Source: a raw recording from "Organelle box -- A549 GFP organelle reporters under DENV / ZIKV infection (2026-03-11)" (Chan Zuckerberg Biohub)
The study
Live human lung adenocarcinoma A549 cells, each well carrying one GFP-tagged organelle marker, were imaged in 3D every 6 h on a spinning-disk confocal, in two uninfected wells, one dengue-infected well and one Zika-infected well for this marker.

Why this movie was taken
It is one of 9 fields from the dengue well (C4) in a systematic collection comparing organelle markers across conditions; it was not chosen for what it shows. Left panel: GFP-tagged RPL36, a marker for ribosomes, as a maximum projection that may not span the whole cell depth; gamma 0.7, and the brightest parts can saturate. Right panel: label-free phase of the same field, one plane, reconstructed from brightfield. Scale 0.353 µm per pixel. Only 4 frames, at 0, 6, 12 and 18 h after the first frame. Filming began a few hours after virus was added; exact delay and dose are not given. No channel reports which cells are infected. Cells can move, divide or detach unseen between frames. Contrast is fixed; bleaching, drift and focus are not corrected. Fields of one well may overlap and are not independent replicates.

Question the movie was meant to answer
Do the distribution or brightness of the ribosome marker, or the shape and number of the cells, change over 18 h in a dengue-exposed well, and does this differ from uninfected and Zika wells?

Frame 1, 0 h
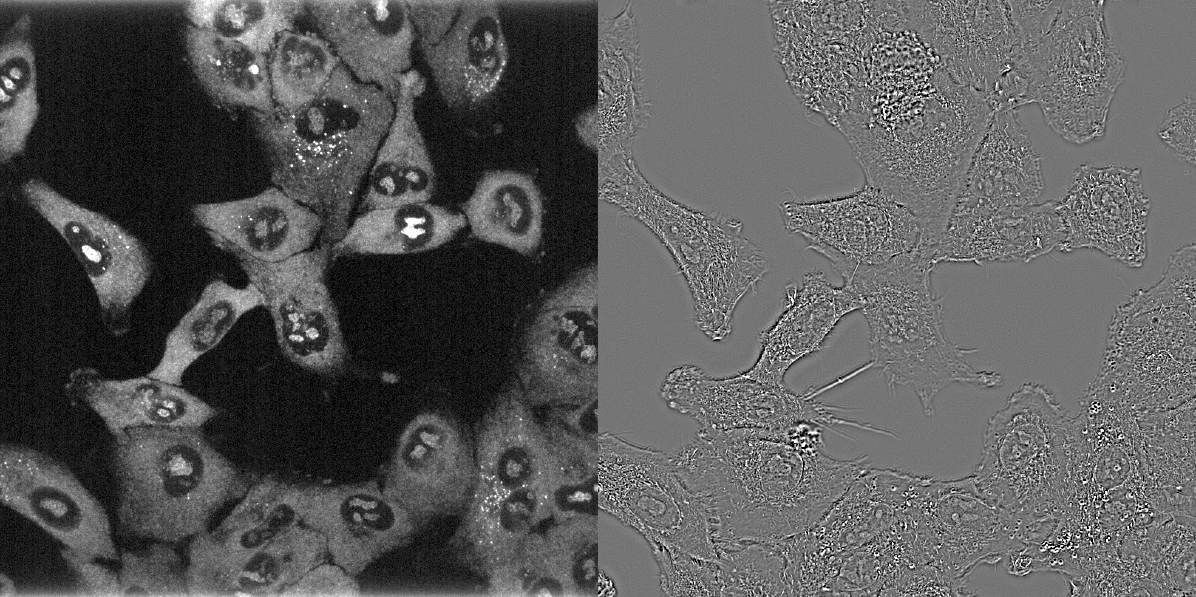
These A549 cells are making ribosomes and using them, and tagged RPL36 follows both stages. RPL36, a large-subunit protein, is made in the cytoplasm, imported into the nucleus and assembled with rRNA in nucleoli; the new subunits are then exported to translate mRNA. The marker fits this cycle: it fills the cytoplasm, is sparse in the nucleoplasm and concentrates in one to several irregular nucleoli per nucleus. Dengue, a positive-strand RNA virus, depends on host ribosomes at the ER and in other work represses host translation, so the movie asks whether this pool or the cells themselves change.

At this point the cells look healthy: spread, angular, in islands separated by open substrate, some with thin filopodia or retraction fibres. Nucleolar signal differs widely between neighbours, probably reflecting differences in tag expression or ribosome assembly. One cell's very bright, H-shaped nucleolar mass resembles separating chromosomes, but it sits inside an intact, dark nucleus, so this is not mitosis. A few cells, notably a large, dim one, carry bright puncta beside the nucleus, possibly lysosomes holding degraded ribosomes or autofluorescent material. With infection unmarked and virus added only hours earlier, none of this variation can be assigned to dengue.

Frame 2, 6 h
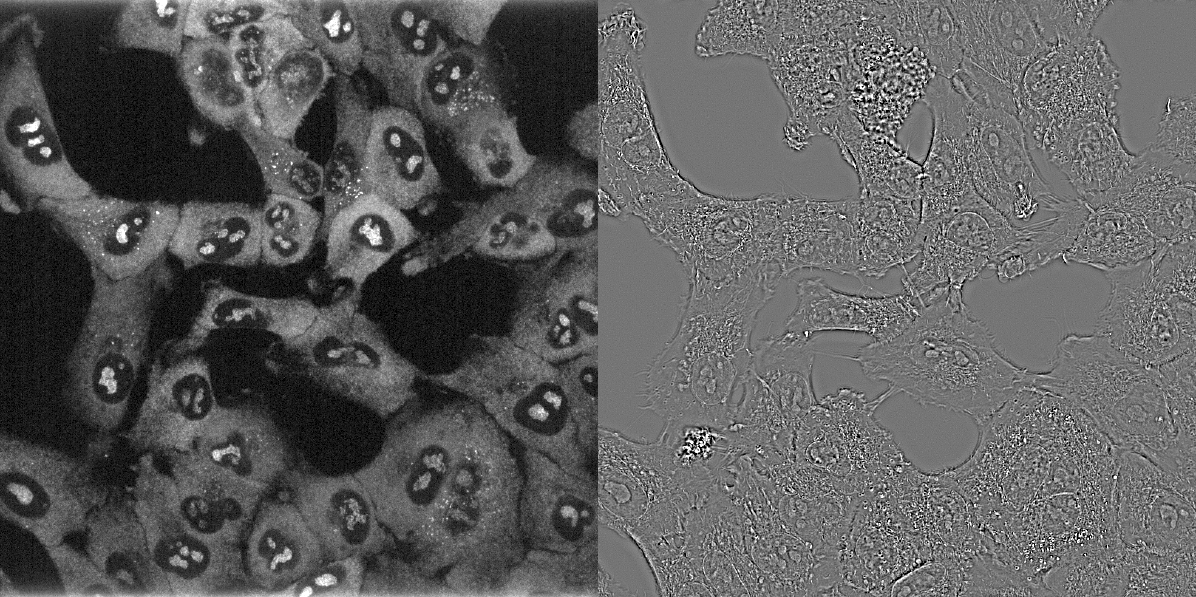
The cells are still growing, moving and probably dividing, with ribosome production apparently intact. The population has become denser, from roughly 27 nuclei in view to nearly 40, and cells now bridge much of the open substrate. That is more than a few hours of division would be expected to add, so migration into the field probably contributes. The refractile, granular cell mass near the top has stayed in place, which argues against a large stage shift.

No mitotic figure is visible, but one division has left its products. Where the large, dim cell with perinuclear puncta lay, two small, dim cells now face each other across a straight shared border, each with a compact nucleus, fine broken-up nucleolar material and a share of the puncta on its far side. They are probably its daughters, still rebuilding nucleoli after mitosis. A compact cell just below has two closely apposed nuclear bodies, so it may be binucleate or recently divided. The other large punctate cell, in the lower right, keeps the two nuclei it had at 0 h, so it is probably stably binucleate.

RPL36 still fills the cytoplasm and marks irregular nucleoli in nearly every nucleus, with no clear dispersal or loss. Nothing here indicates dengue damage, though early infection could leave this marker unchanged.

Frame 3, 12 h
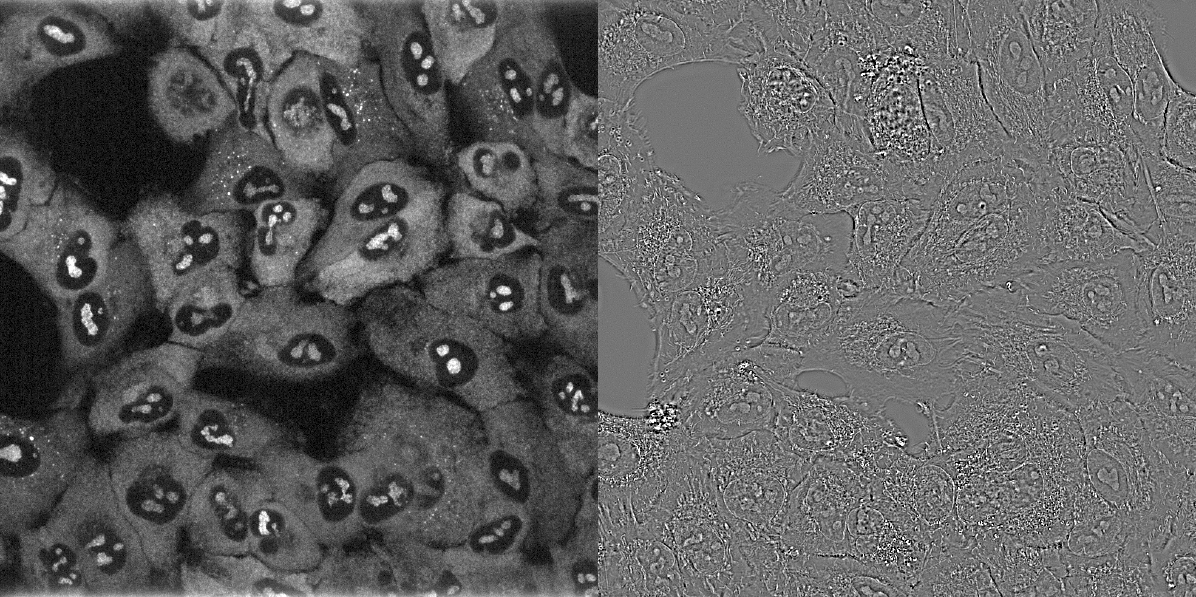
The cells have kept spreading toward a continuous sheet, and ribosome assembly appears to continue in most of them. They now cover the large central gap and much of the lower one, and visible nuclei rise from about 40 to the mid-40s. Growth and migration could both contribute; no mitotic figure is visible.

Nucleoli now stand out more from the cytoplasm: their median signal is about 2.6 times that of the surrounding cytoplasm, against 2.0 at 6 h and 1.8 at 0 h. The cytoplasm has dimmed while nucleolar signal has held since 6 h, so cells thinning as they spread is a likelier reason than faster ribosome assembly. A few cells keep faint, diffuse nucleolar signal, including a rounded, granular cell at the upper gap. Similar cells stood in this group at 0 and 6 h, which argues against a new collapse of ribosome production; they may be taller cells poorly sampled by the projection.

The central pair of adjacent nuclei probably belongs to two neighbours, already touching at 6 h, that now overlap; the brighter one is the cell with the massive nucleolus seen since 0 h. The compact cell suspected of being binucleate now has a nucleolar strand joining its nuclear lobes, favouring one constricted nucleus. A small cell beyond the central pair retains a round, ribosome-free compartment, a vacuole or a nuclear lobe lacking a nucleolus.

No widespread rounding or marker loss suggests dengue damage, though infection remains unreported.

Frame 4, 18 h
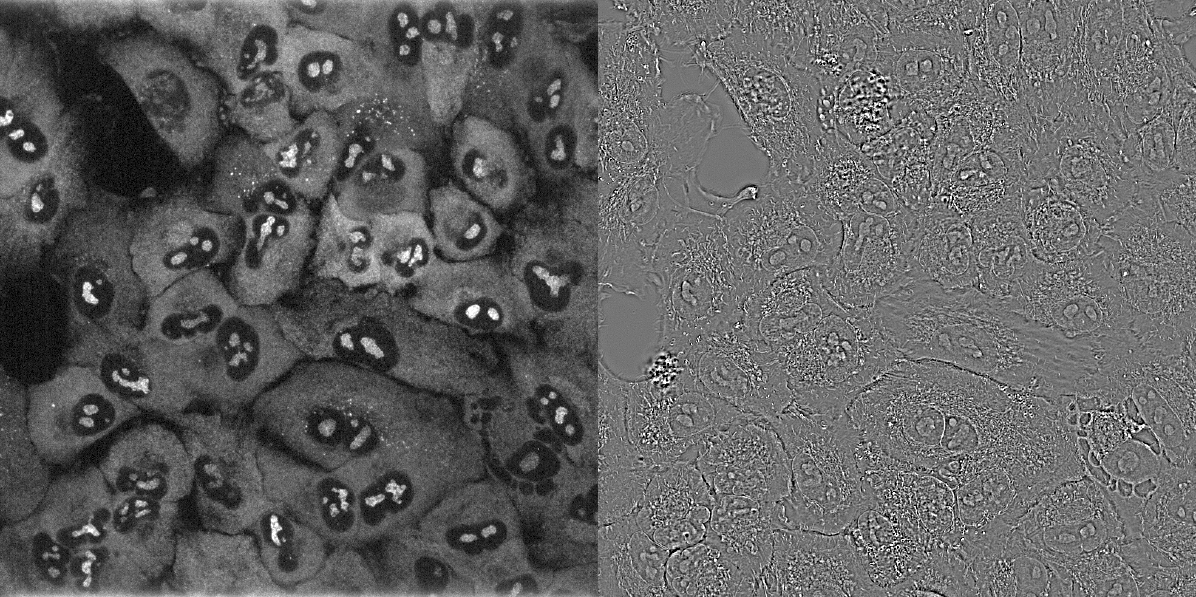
The cells are completing a nearly continuous sheet, closing the central and lower gaps, but their number has levelled off at mid to upper 40s. Open substrate remains at the left edge and upper left. RPL36 still marks cytoplasm and discrete nucleoli in most cells, and nucleolar contrast against cytoplasm has not risen further, so ribosome production appears maintained. No mitotic figure is visible, but two similarly bright cells now sit side by side where one bright cell with a massive nucleolus lay at 12 h; they are probably its daughters.

The clearest new change is one lower-right cell with about a dozen RPL36-free compartments beside its nucleus and along its margin, most about 3 to 6 µm across, with borders sharp in phase. The cell in that place had uniform cytoplasm at 12 h, so they probably formed within six hours. They may be swollen vacuoles from ER, endosomes or macropinosomes, though some along the margin could be fluid pockets between cells. Viral stress is possible, but so is virus-independent injury; one cell cannot decide.

The granular cell at the upper gap has flattened and elongated, arguing against death. Its nucleolar signal remains faint, but its nucleus still looks coarse in phase, so a raised nucleus remains a possible explanation. The constricted nucleus persists with nucleolar material entering its neck, supporting one nucleus. A large, flat, punctate cell has two closely apposed nuclei; it is probably the binucleate cell already present at 0 and 6 h, so its two nuclei would predate this movie.

No population-wide ribosome redistribution appears by 18 h.

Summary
A549 cells continually build ribosomes: RPL36 is made in the cytoplasm, joins rRNA in nucleoli and returns in subunits that translate mRNA. The tagged protein marks both ends of this route from 0 to 18 h, filling the cytoplasm and concentrating in nucleoli within a darker nucleoplasm. That pattern is consistent with continuing assembly, but it does not measure assembly or translation rates.

The clearest change is in the population. At 0 h, about 27 nuclei lie in separated islands. By 6 h there are nearly 40 and cells bridge the gaps; by 12 h there are mid-40s, and by 18 h mid to upper 40s in a nearly continuous sheet. Migration and division probably both contribute. No mitotic figure was caught, but two probable daughter pairs appear: small punctate twins at 6 h, and two bright neighbours at 18 h where one bright cell lay before.

The median nucleolus-to-cytoplasm ratio rises from about 1.8 at 0 h to 2.0, 2.6 and 2.5, mainly because cytoplasm dims as cells spread and crowd; the nucleolar signal itself changes little. At 18 h, one cell at the lower right carries RPL36-free compartments that were absent at 12 h.

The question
Cell number and coverage rise, nuclei mostly between 0 and 6 h, without widespread rounding or loss. RPL36 keeps its basic distribution in all four frames. Neither trend is specific to dengue. In two uninfected fields, one from each well, cells also spread to cover most of the substrate, and the same ratio rises from 1.8 to 3.0 and from 1.9 to 2.6. A Zika field goes from 1.6 to 3.2, with a larger fall in cytoplasmic signal. Rounded, mitotic-looking cells appear in two other dengue fields and in an uninfected one, so at least some cells in the dengue well still appear to divide.

I therefore see no dengue effect on ribosome distribution here, but an effect is not excluded. No infected cell is identified, dose is unknown and only a few fields per condition were compared. The marker is also blind to one expected change: dengue drives ribosomes off polysomes, measurable by 18 h after high-dose infection in Huh7 cells, with similar repression in A549 (PMC5225315), which need not move RPL36.

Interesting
1. One cell at 18 h has about a dozen RPL36-free compartments, mostly 3 to 6 µm, that probably formed within six hours. Similar ones appear in several clustered cells of one Zika field at 18 h, but I saw no such clusters in the two uninfected fields. Zika is known to cause ER-derived vacuoles (PMC6971992); whether dengue did so here is a guess from one cell. Test with ER, LAMP1 and dextran labels plus NS3 or dsRNA staining, and compare frequency between wells.

2. Cells near the upper gap have faint, diffuse nucleolar RPL36 from 0 to 18 h, and one flattens rather than dying. An uninfected field has a similar cell, so dengue is not needed. Low ribosome assembly, low tag expression or a nucleus outside the projected depth could explain it. Test with full z-stacks, fibrillarin staining and an EU pulse for new rRNA.

3. The rise in nucleolar contrast is shared by infected and uninfected wells, so it probably reflects thinning of the cytoplasm as cells spread and crowd rather than infection. The steeper change in the Zika field is a single case. Test with z-stacks that give total RPL36 per cell, paired with rRNA synthesis measurements, across all fields.

